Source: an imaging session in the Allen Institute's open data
# A seesaw among a few cells, and a band of fast ones, in mouse visual cortex

Most of the 3,664 neurons recorded in this block of primary visual cortex behave as individuals. Each fires at its own moments of a film and shares little of its variability with its neighbours. About 4% stand out. These cells are active much of the time, and they rise and fall together across hundreds of micrometres. Two groups of them sit at opposite ends of a seesaw. The start of running tips it one way. One film, played over and over, held it the other way for most of half an hour, while the mean activity of the surrounding cells barely moved.

The block held a second surprise. When the scene changed abruptly, cells at one depth began firing roughly 50 ms before the cells just above them, and the cells below were on average no faster than those above.

## The circuit and the experiment

Primary visual cortex receives signals from the eye through the thalamus, mainly in layer 4, and passes them to layers 2 and 3. Most of its neurons are excitatory. The inhibitory minority includes parvalbumin (PV) cells, which follow local excitation, and somatostatin (SST) and vasoactive intestinal peptide (VIP) cells, which inhibit each other. The sparse neurons of layer 1 are also inhibitory. These classes are often recorded one at a time.

In this 20-week-old male mouse, neurons of all classes could express the calcium indicator jGCaMP8s, in a form tethered within the cell body. No marker distinguished the classes, so every cell identity proposed below is a guess from behaviour and anatomy. Eight planes, each 400 µm square, were imaged 10.7 times a second at nominal depths from 45 to 318 µm. Cell bodies were smallest and most crowded at 239 µm and half as large again in area at 318 µm, so the planes probably run from layer 1 through layer 4 to the top of layer 5.

The mouse had no task and was free to run on a disc. Over 76 minutes it saw 28 films once each, then one 81-second film 20 times in a row, then 27 more films once each. The pictures themselves were not available for this account. Activity is given as percent change in fluorescence, which is not a firing rate and is understated because the baseline includes the detector's dark signal. "At rest" means at least 10 seconds away from any running.

## Most cells carry a sparse, steady record of the film

Nearly every detected cell, 3,659 of 3,664, followed the repeated film more consistently than chance, though silent cells may have escaped detection. A single showing was nevertheless noisy. The median correlation between a cell's responses to two showings rose from 0.15 at 87 µm to 0.31 at 200 µm, and was 0.25 to 0.28 below that. Cells from 87 to 200 µm were the most selective. On a sparseness scale where 1 means firing at only one moment, they scored about 0.78, against 0.64 to 0.68 deeper down.

Together the cells were precise. Their pattern on a held-out showing identified the correct half-second of the film 92% of the time, where chance is 0.6%, and did equally well at rest and during running.

Repetition did not wear this record down. Mean activity was 5.5% on the second showing and 5.7% on the seventeenth, both seen almost wholly at rest, above a baseline that itself crept slightly upward. Patterns from quiet showings 11 to 15 repeats apart were about as alike as neighbouring ones (correlations of 0.32 and 0.34). The preceding scene left only a brief trace. The first showing followed a different film from all the others, yet its pattern matched theirs within about half a second, and the indicator's decay could explain even that delay. The likely basis is stable visual tuning, with noise that is mostly private to each cell and so averages out.

## A few cells fluctuate in tight groups

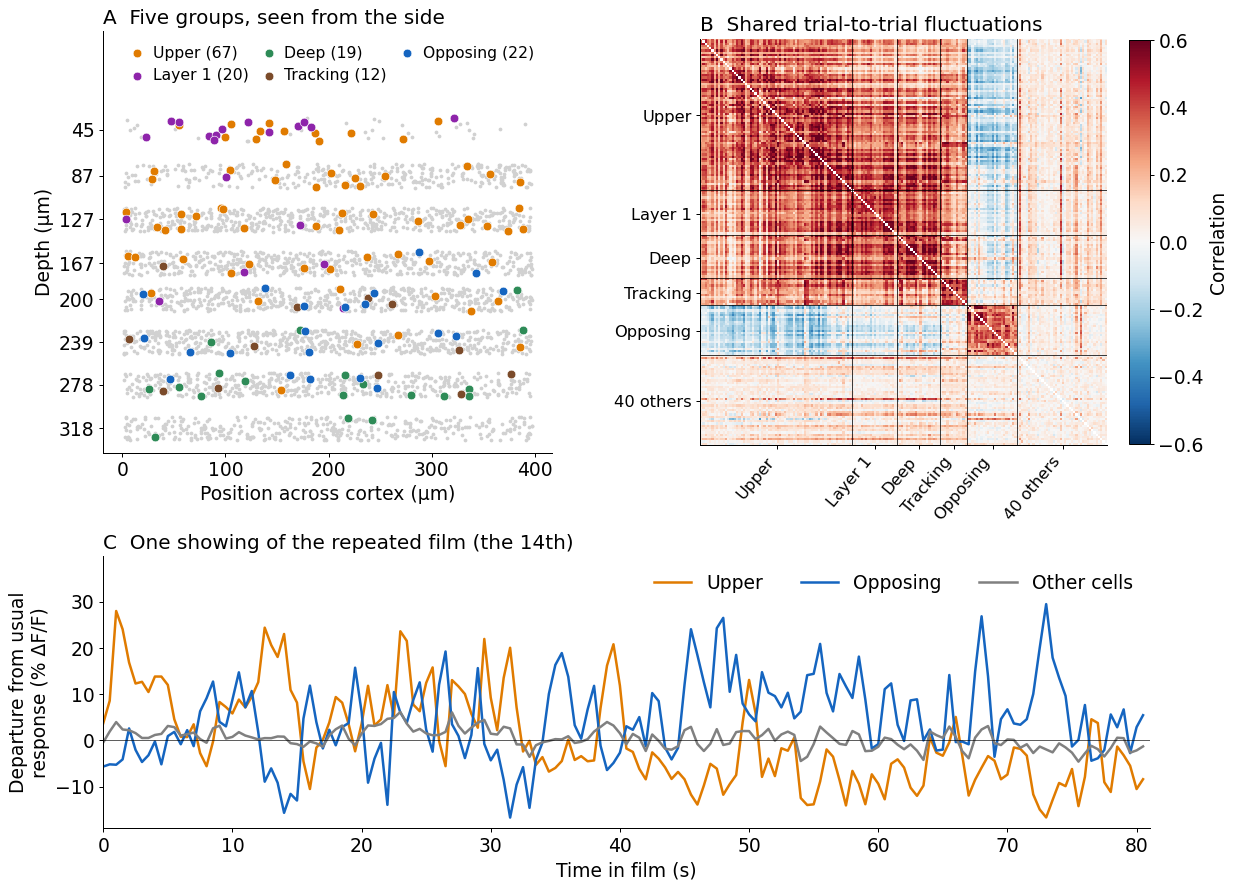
During the films shown once, 13 sets of a dozen or more cells tended to be active together, a count that depends on how strictly a set is defined. Cells could do that merely by liking the same pictures. The repeated film offers a separate test: do they also depart together from their usual responses? Eight sets did so only modestly, with pairwise correlations of 0.12 to 0.21. The tightest five, 140 cells in all, had correlations of 0.34 to 0.46 (panels A and B). Among the remaining 3,524 cells, called ordinary here, the average was 0.035.

The five groups differed in place and build. The **upper group** had 67 cells, mostly above 200 µm, with cell bodies 17% smaller in area than their neighbours'. The **layer 1 group** had 20 cells, 13 of them in the top plane. The **deep group** had 19 cells, mostly at 278 µm and of normal size for that depth. The **tracking group** had 12 large cells that closely followed the summed activity of the ordinary cells. The **opposing group** had 22 cells between 167 and 278 µm, and is named for its relation to the upper group.

Similar tuning would predict correlations of only 0.05 to 0.16 within these groups. Members more than 200 µm apart and in different planes still correlated at 0.29 to 0.46, which rules out one cell being seen twice. The coupling survived at rest (0.27 to 0.41) and after removal of the glow from surrounding tissue (0.28 to 0.44). The groups are not all sharply separate, however. The upper, layer 1 and deep groups shared much of their fluctuation, with correlations of 0.69 to 0.79 between their averages, and may be parts of a continuum.

These cells are probably inhibitory. Their fluorescence varied continually, whereas ordinary cells gave rare large bursts. Skewness, a measure of that burstiness, was 0.5 to 1.5 in the groups and 2.6 in ordinary cells. The same contrast separates identified interneurons from pyramidal cells (Dipoppa and colleagues, Neuron, 2018), and interneurons of one molecular class are known to fluctuate together (Bugeon and colleagues, Nature, 2022). A cell that pools many local inputs averages away their private noise and keeps what they share, which would produce such coupling.

## Two groups sit on a seesaw

When the upper group was more active than usual for a given moment of the film, the opposing group tended to be less active. Panel C above shows one of the clearer showings, during which the mouse ran on and off. Over all showings, the correlation between the two group averages was −0.35. It was negative in each of the 20, and in 88% of the individual cell pairs spanning the groups. Mismatching the showings gave values between −0.08 and +0.11.

This runs against the grain of the tissue. Random sets of ordinary cells from the same depths correlated at +0.51, and the background glow around the two groups at +0.85. Both groups also correlated positively with the ordinary population, the upper at 0.59 and the opposing at 0.27. So the two share a common drive, and something else pushes them apart.

Running is only part of that push, since the correlation was still −0.25 at rest. The antagonism was as strong for pairs more than 200 µm apart as for close ones, and neither group clearly led the other. It was carried mainly by upper-group cells at 167 µm and above. It was much less visible during the films shown once (−0.12), where the responses to the pictures could not be subtracted.

The simplest guess is that the upper group is rich in VIP cells, the opposing group in SST cells, and the tracking group in PV cells. Small, superficial, running-activated cells fit the VIP class. VIP and SST cells inhibit each other and prefer different visual contrasts (Millman and colleagues, eLife, 2020). Mutual inhibition would turn any small advantage for one side into a loss for the other. An outside input that excites one group and suppresses the other, tied perhaps to arousal or eye movements, would look the same, and this recording cannot separate the two mechanisms.

## The repeated film tilts the seesaw

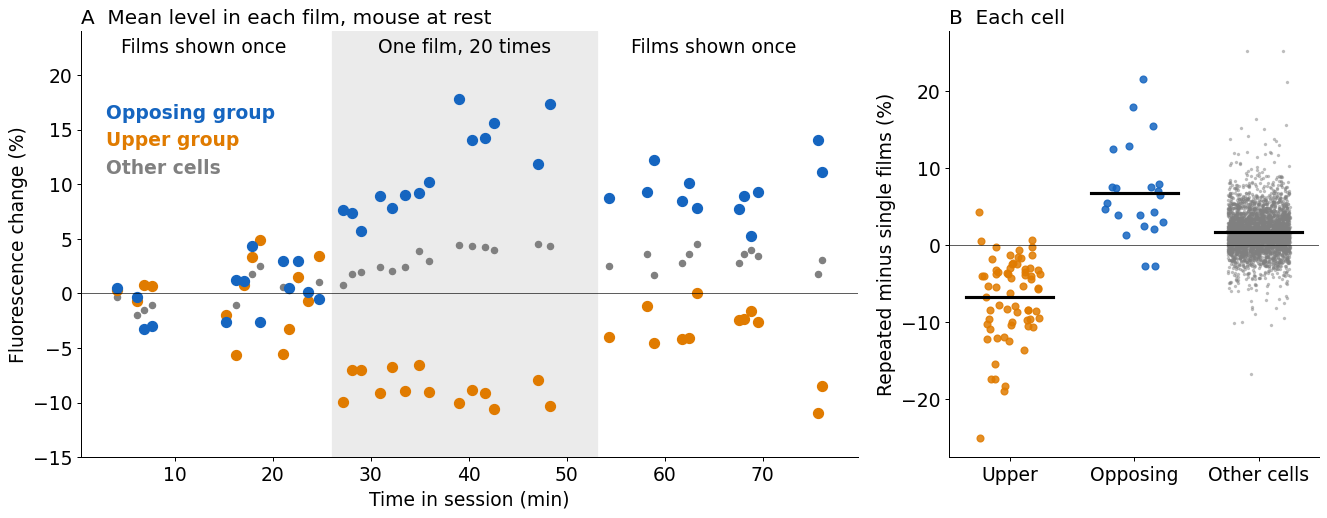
With the mouse at rest, the upper group was 6.8% dimmer during the repeated film than during the films before and after it. Of its 67 cells, 64 went down. The opposing group was 6.8% brighter, with 20 of 22 cells going up. Ordinary cells rose by 1.6%. The upper group makes up under 2% of the population, yet it supplied 31 of the 50 most suppressed cells.

The tilt was larger during running, at −9.7% and +13.2%. Membership of both groups rested on the films shown once, so selection is unlikely to have created it. The tissue around both groups brightened slightly, which cannot explain changes in opposite directions, and focus drifted by under 1 µm in the whole session.

This looks like a signature of familiarity. In other work, familiar images suppress VIP cells that novel images excite (Garrett and colleagues, eLife, 2020). SST cells become more active as a grating grows familiar over days (Hayden and colleagues, Journal of Neuroscience, 2021).

But the timing argues against the tilt having been learned during these 20 showings. It was already there in the first. Compared with the earlier films, the upper group was down 9.9% and the opposing group up 7.6%. The upper group fell no further with repetition. The opposing group did climb, to 17% by the seventeenth showing, but it was also climbing more slowly across the whole session and stayed about 9% up afterwards. Two of the last three films of the day, each shown once, came with a tilt as large as the repeated film's, in a minute of rest after a long run.

This film's content may favour the opposing group, or the mouse may have known the film from an earlier day, which the available records do not settle. Content is the more economical explanation, since strong, extended patterns are thought to favour SST over VIP cells. In either case, two stretches of film that evoke nearly the same average activity can leave these groups in quite different balance.

## Three groups follow running, most strongly at its start

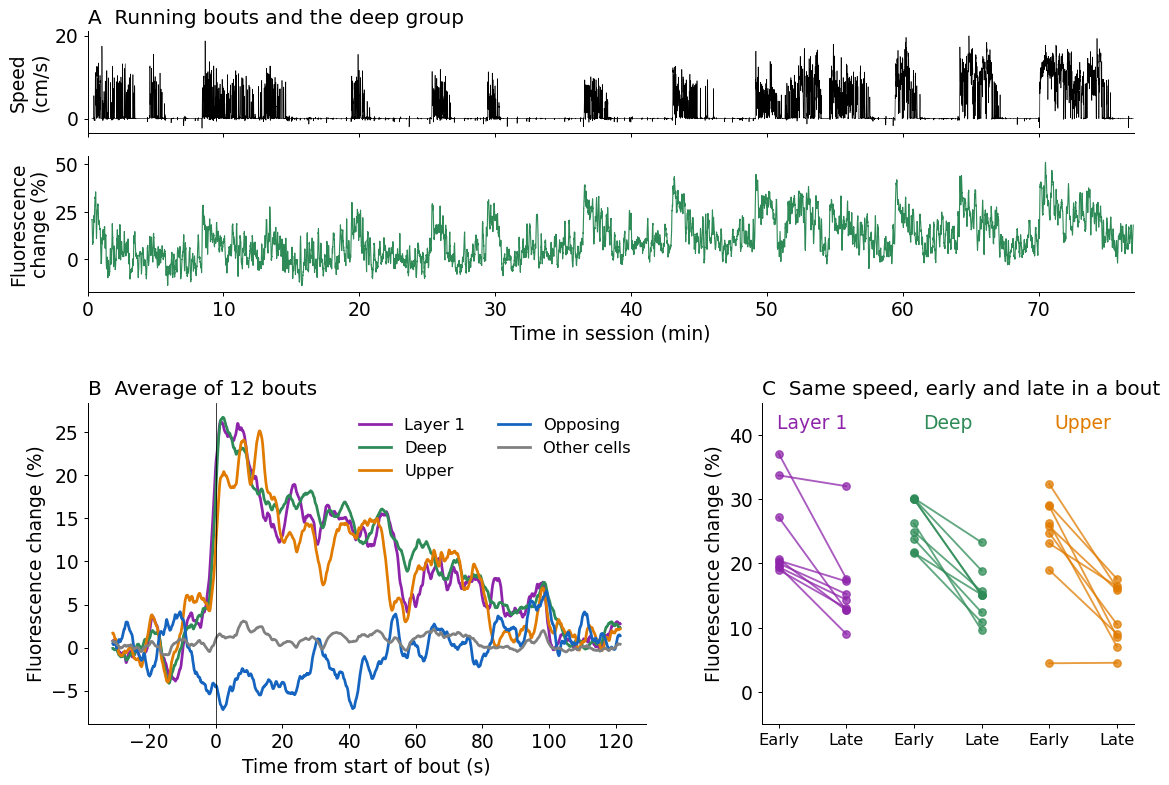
The mouse ran in 13 bouts, which began a median of 5.7 minutes apart. A typical bout started abruptly and then broke up into short dashes over about three minutes. The deep group's activity traced this cycle as a sawtooth (panel A).

In the first 10 seconds of a bout, the layer 1 group brightened by 25%, the deep group by 24% and the upper group by 21% (panel B). Each rose in all 12 bouts that had a quiet baseline. The tracking group rose by 7% and ordinary cells by 1.9%. The opposing group fell by 4.5%, though only in 9 of the 12 bouts. Movement of the brain is an unlikely cause, since the tissue around the three rising groups gained less than a tenth as much light as the cells did.

The rise then faded, largely because the running did. Slow trends aside, the last several seconds of running accounted for 31 to 60% of the variation in these three groups, and time since the bout began added at most 4 points. Yet the start did count for something (panel C). Nine bouts allowed a comparison between moments of running in the first 15 seconds and more than a minute in, at nearly identical speeds of 9.5 and 9.4 cm/s. The deep group's elevation fell from 27% to 15% and the layer 1 group's from 24% to 16%, in all nine bouts. The upper group's fell from 24% to 12%, declining in eight. The later running was more broken, filling 42% of the time against 84%, and allowing for that left falls of 4 to 7 points.

Ordinary cells registered running too. Because they fire so little, their small brightening at the start of a bout meant about 30% more firing, as inferred from the fluorescence. About 49% were reliably more active with running and 11% less active, but the median correlation was just 0.05, against 0.45 in the layer 1 and deep groups. The opposing group was split, with five cells more active and nine less, so it is probably not a single uniform type. It also fits the SST guess imperfectly, since running increases the responses of identified SST cells to large stimuli (Dipoppa and colleagues, 2018).

A plausible cause of the rise is acetylcholine or noradrenaline, which accompanies running and may surge as the animal rouses. Interneuron types differ in their acetylcholine receptors in step with how brain state affects them (Bugeon and colleagues, 2022). Adaptation within the cells could also explain the fade. No pupil measurement was available, so arousal is an inference.

## Scene changes excite one depth first

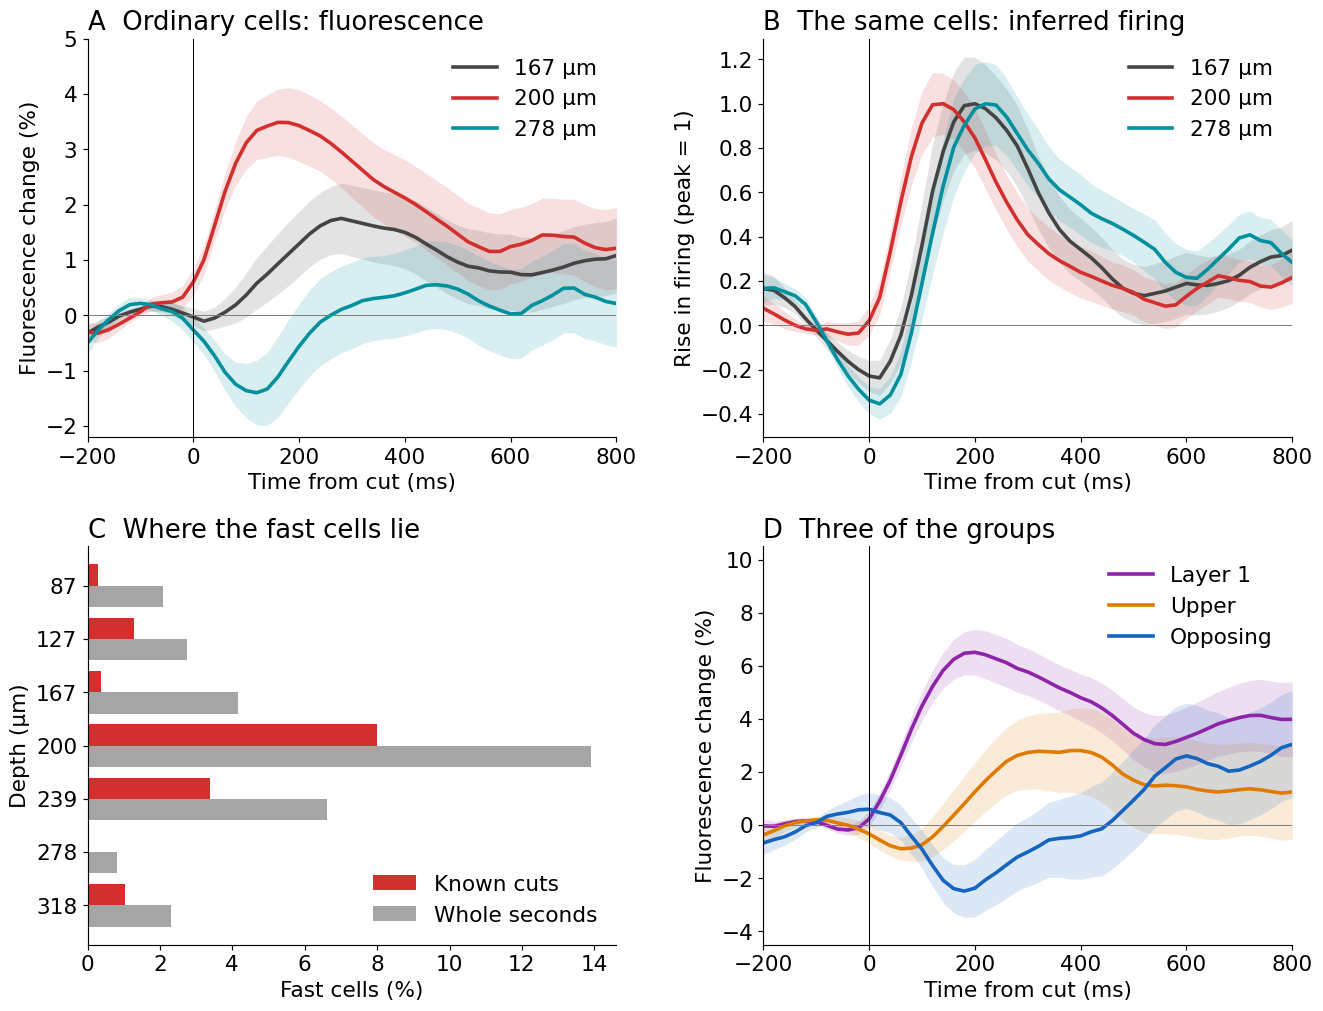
The 54 cuts leading into films shown once reveal the order in which cells respond to a sudden change. The fluorescence of ordinary cells at 200 µm reached half its peak about 45 ms after a cut. At 127, 167 and 239 µm it took about 150 ms, and at 278 µm it first dipped (panel A; shading is the standard error). The absolute times are uncertain by a few tens of milliseconds, but the order is firm. The 167 and 200 µm planes were scanned at the same instant, and the deeper one had the larger early response at 46 of the 54 cuts.

The gap of about 100 ms in fluorescence overstates the gap in firing, probably because the fading glow of cells that preferred the old scene masks the new response. In inferred firing, the 200 µm plane led the 167 µm plane by about 55 ms (95% interval 34 to 88). Cells at 278 µm responded clearly too, about 70 ms behind the leaders (panel B).

A minority of cells stood out. In all, 84 ordinary cells rose consistently within 160 ms of a cut, across many different scenes, where chance would give about three. They made up about 8% of cells at 200 µm and 3.4% at 239 µm, but under 1% at 167 and 278 µm (panel C). Those at 200 µm peaked at about 120 ms and had lost half their signal by 380 ms. They responded as strongly at rest as at other times, and did not weaken over the showings of the repeated film.

The films appear to contain further cuts near some of their whole seconds. These give an independent check on the order, though not on the absolute times, which came out about 40 ms earlier. Averaged over about 2,900 whole-second marks, the 200 µm plane again led, by about 110 ms in fluorescence and 35 ms in inferred firing, and again held the most fast cells, about 14%. Two thirds of the original fast cells responded at these marks, against 5% of ordinary cells overall.

The fast cells are not another tight group. At 200 µm they fired in sparse bursts, were of normal size, and shared almost no trial-to-trial variability (0.046). They look like excitatory cells that each receive a similar fast input. They also fired during other stretches of film, so they probably prefer rapid change in general. My guess is that they lie in the upper part of layer 4 and receive a transient stream of thalamic input. With planes 40 to 60 µm apart here, the band could be as much as 100 µm thick. The surprise is that the 239 µm plane, probably also in layer 4, was on average no faster than layers 2 and 3.

## Layer 1 responds early, and the opposing group late

The layer 1 group was about as quick as the fast band. Its fluorescence reached half its peak at 78 ms (interval 61 to 98), peaked at 6.5%, and rose at 49 of the 54 cuts (panel D above). In inferred firing it was level with the 200 µm plane. This was not a by-product of the mouse starting to run. Speed did not change at cuts, and the early response was 4.6% at rest and 4.8% otherwise. Ordinary cells in the planes just beneath layer 1 fired about 55 ms later, so they are unlikely to be its source. Direct input from thalamic axons, some of which end in layer 1, is a reasonable guess.

The two ends of the seesaw followed later and much less consistently. On average the upper group brightened at about 200 ms. The opposing group first dipped, much as ordinary cells at 278 µm did. The dip was marginal at the known cuts but recurred at the whole-second marks (p = 0.001). The group's later brightening was not reliable, but its inferred firing did rise, well after the others, at roughly 200 to 400 ms. A late rise would suit SST cells, whose excitatory synapses strengthen during sustained firing.

The layer 1 group thus responds both when the scene changes and when the animal starts to run. At both events the opposing group tends to fall back. If the proposed identities hold, a new scene and a new bout of activity may each briefly loosen SST inhibition of the surrounding excitatory cells. That remains a hypothesis from one session in one mouse, and molecular labelling of these same cells would be its first test.

